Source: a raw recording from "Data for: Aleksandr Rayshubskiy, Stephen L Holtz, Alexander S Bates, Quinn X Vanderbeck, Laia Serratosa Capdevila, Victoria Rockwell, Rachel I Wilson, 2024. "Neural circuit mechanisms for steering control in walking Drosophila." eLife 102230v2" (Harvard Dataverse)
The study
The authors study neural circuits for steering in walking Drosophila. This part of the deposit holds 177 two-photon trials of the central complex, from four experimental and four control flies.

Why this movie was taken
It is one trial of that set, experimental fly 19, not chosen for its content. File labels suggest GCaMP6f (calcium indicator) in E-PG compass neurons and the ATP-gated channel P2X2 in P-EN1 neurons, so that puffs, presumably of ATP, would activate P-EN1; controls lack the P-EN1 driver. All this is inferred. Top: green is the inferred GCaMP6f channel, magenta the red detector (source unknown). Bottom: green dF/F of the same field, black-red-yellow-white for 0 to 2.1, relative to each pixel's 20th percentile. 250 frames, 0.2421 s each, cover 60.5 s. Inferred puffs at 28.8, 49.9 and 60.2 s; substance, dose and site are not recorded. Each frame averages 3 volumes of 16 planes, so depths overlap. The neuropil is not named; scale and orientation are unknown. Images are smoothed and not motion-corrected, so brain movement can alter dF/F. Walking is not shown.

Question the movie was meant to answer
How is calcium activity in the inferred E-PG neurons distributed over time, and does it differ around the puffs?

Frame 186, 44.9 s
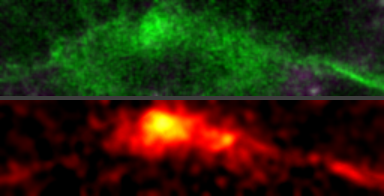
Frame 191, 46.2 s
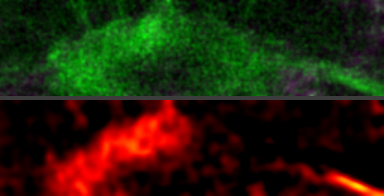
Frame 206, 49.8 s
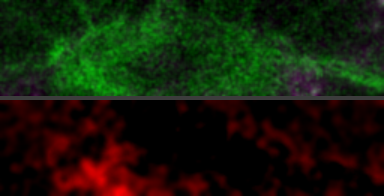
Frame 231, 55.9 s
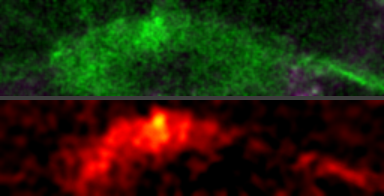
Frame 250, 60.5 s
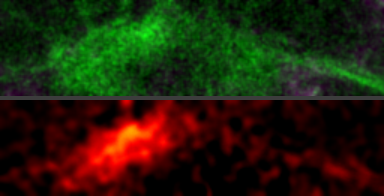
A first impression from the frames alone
After the second puff the bump is displaced, then returns to its pre-puff sector, peaks there, and continues past it. Frames: the bump sits low on the opposite flank at 49.8-50.1 s and reaches the foot of the process-bearing flank by 51.3 s. It turns back by 51.8 s and exceeds 2.1 dF/F in about its original sector at 53.2-53.9 s, with raw GCaMP6f at its brightest in the sheets. It then carries on in the reversed sense to the crest (55.9 s) and slightly onto the process-bearing side (56.9 s). The notes call the late surge a possible turn but do not point out that it falls where the bump started. Established: turns move the bump, and P-EN activation can displace it. Inference: the circuit was pushed off its heading and the fly made a corrective turn that brought the bump back and overshot. If so, the delayed surge is the steering response and not the drug response. One event, walking unseen.

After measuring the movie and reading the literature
Fly compass signal knocked away, then returns
After a puff meant to activate neurons that turn the fly's internal compass, the compass signal went to the far side of the ring and came back about three seconds later to where it had been, a sequence the source paper already reports as a corrective turn, although in this movie the signal came back about as often without a puff.

Two things weaken this finding as evidence of steering. Walking is not in the data, so no turn can be seen. And bump excursions without a puff also come back: 36 of 72 overlapping pseudo-puff windows, 24 of 44 in this movie. Across 12 puffs in flies 19 and 17, only 4 late phases fell within 30 deg of the starting phase, no better than shuffled pairings (p = 0.69).

The event itself is largely as described. Before the second puff the bump sits on the left flank, at 1 deg, having drifted there from the crest; it has begun to move one frame before the logged puff. It then slides along the lowest visible part of the ring, reaches about -125 deg near 51 s, turns back and flares at -14 deg from 53 to 54 s. Motion correction leaves this unchanged. Four sectors are cropped away, so the true turning point may be hidden. Depth projection and averaging blur timing but would not create the movement.

Two parts of the wording fail. The bump did not have its highest dF/F on return: it was higher at the displaced site (2.93 against 2.30), and the brightest raw frame of the movie follows the first puff. And it was not seen to continue past its start: it fades at 55 s and reappears higher up, settling at 87 deg, near the 80 deg it had held at 33-41 s.

The jump is solid. In 4 of 4 experimental movies, from three flies and 16 puffs, activity appears at one site per fly, with half-rise within 0.24-0.73 s for 14 puffs. The control trial shows weaker activity at scattered delay, marginally tied to the puffs (p = 0.03). With the paper's criteria as I coded them, 6 of 15 eligible experimental puffs and 1 of 7 control puffs were followed by a return; a random starting point would score about 30% in the same experimental traces. Large, fast out-and-back excursions are rarer without a puff (1 of 64 windows here, 3 of 30 in fly 19 t05), which is the one measurement favouring a link to the puff.

The source paper supplies what the pixels cannot. It states that PEN1 neurons were puffed with ATP, that the bump tended to jump to the same location, and that a compensatory turn brought it back in 40% of trials, usually 1.0-1.5 s after the jump, with DNa02 often firing just before the turn. Figure 4's caption describes this sequence. The reader's inference is thus the paper's own conclusion, shared with Green et al. 2019, which I could not open. For this single event I put a corrective turn at about 45% and a coincidental one at about 35%.

What is left is one bright return, not repeated in the two other returns compared. The finding is ordinary for this experiment and already published.

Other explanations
1. Coincidental turn or wandering that happened to pass the old sector. For: pseudo-puff excursions return in 36 of 72 overlapping windows, 24 of 44 in this movie; a random start is hit in about 30%; no pre/late link; paper reports 35% returns among control jumps. A stricter test (>90 deg out, <30 deg back within 4.6 s) found only 1 of 64 here and 3 of 30 in fly 19 t05, which favours the puff sequence for large, fast excursions. About 35%.
2. Relaxation of the ring or landmark anchoring as ATP clears, without a turn. For: walking unseen. Against: bright return (amplitude is known to vary with angular velocity) and later move to the crest. About 15%.
3. Fixed rebound sector or slow drug effect. For: fly 17 late R 0.78; in fly 17 other puffs' start positions are hit as often as its own (0.56 against 1 of 4). Against: fly 19 late R 0.16; a leave-one-out fixed model is no better (median error 103 against 93 deg). About 5%.
4. Movement, saturation, crop or averaging. Crop hides the turning point; none explains the ordered movement. Under 3%.
5. Response to the puff without P-EN1. Control fly 01 also lights its bottom sector after puffs: weaker, half-rise 0-2.9 s, circular-shift p = 0.03, with similar events not following puffs. One control trial only; the paper calls such jumps rare and coincidental. It does not match the fast experimental timing.

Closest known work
PMC12279373 (source, opened): same experiment, jump, delayed return and interpretation, with walking and DNa02 recorded; it does not, in passages read, single out a bright return or onward move. That one event is all that is left.
Green et al. 2019 (PMC6688177 tried, not in the open collection; known only through the source): PEN stimulation moves the bump and a compensatory turn follows.
PMC5440168 (passages read): bump amplitude varies with angular velocity; no P-EN ATP puff in the passages read.
PMC10881397 (passages read): cue jump followed by corrected heading; different perturbation.
PMC10881393 (abstract only): heading compared with goal to give a steering signal.

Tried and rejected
- Pre-puff phase predicts late phase: not supported (p = 0.69).
- Returns above chance under the paper's criteria as I coded them: 6 of 15 against about 30% for a random start; pseudo-puffs 36 of 72: not supported.
- Puff 1 in this movie counts as a return only by crossing a start position that was itself moving (pre SD 57 deg).
- Fixed rebound sector: not supported in fly 19.
- Brighter return as a rule: 0 of 2.
- fly19_trial11 as no-puff test: stripes only.
- Control activity as a new finding: one trial, p = 0.03, addressed by the paper.
- First motion script failed, redone.
- Null windows overlap and are absent in fly 17 and the control.

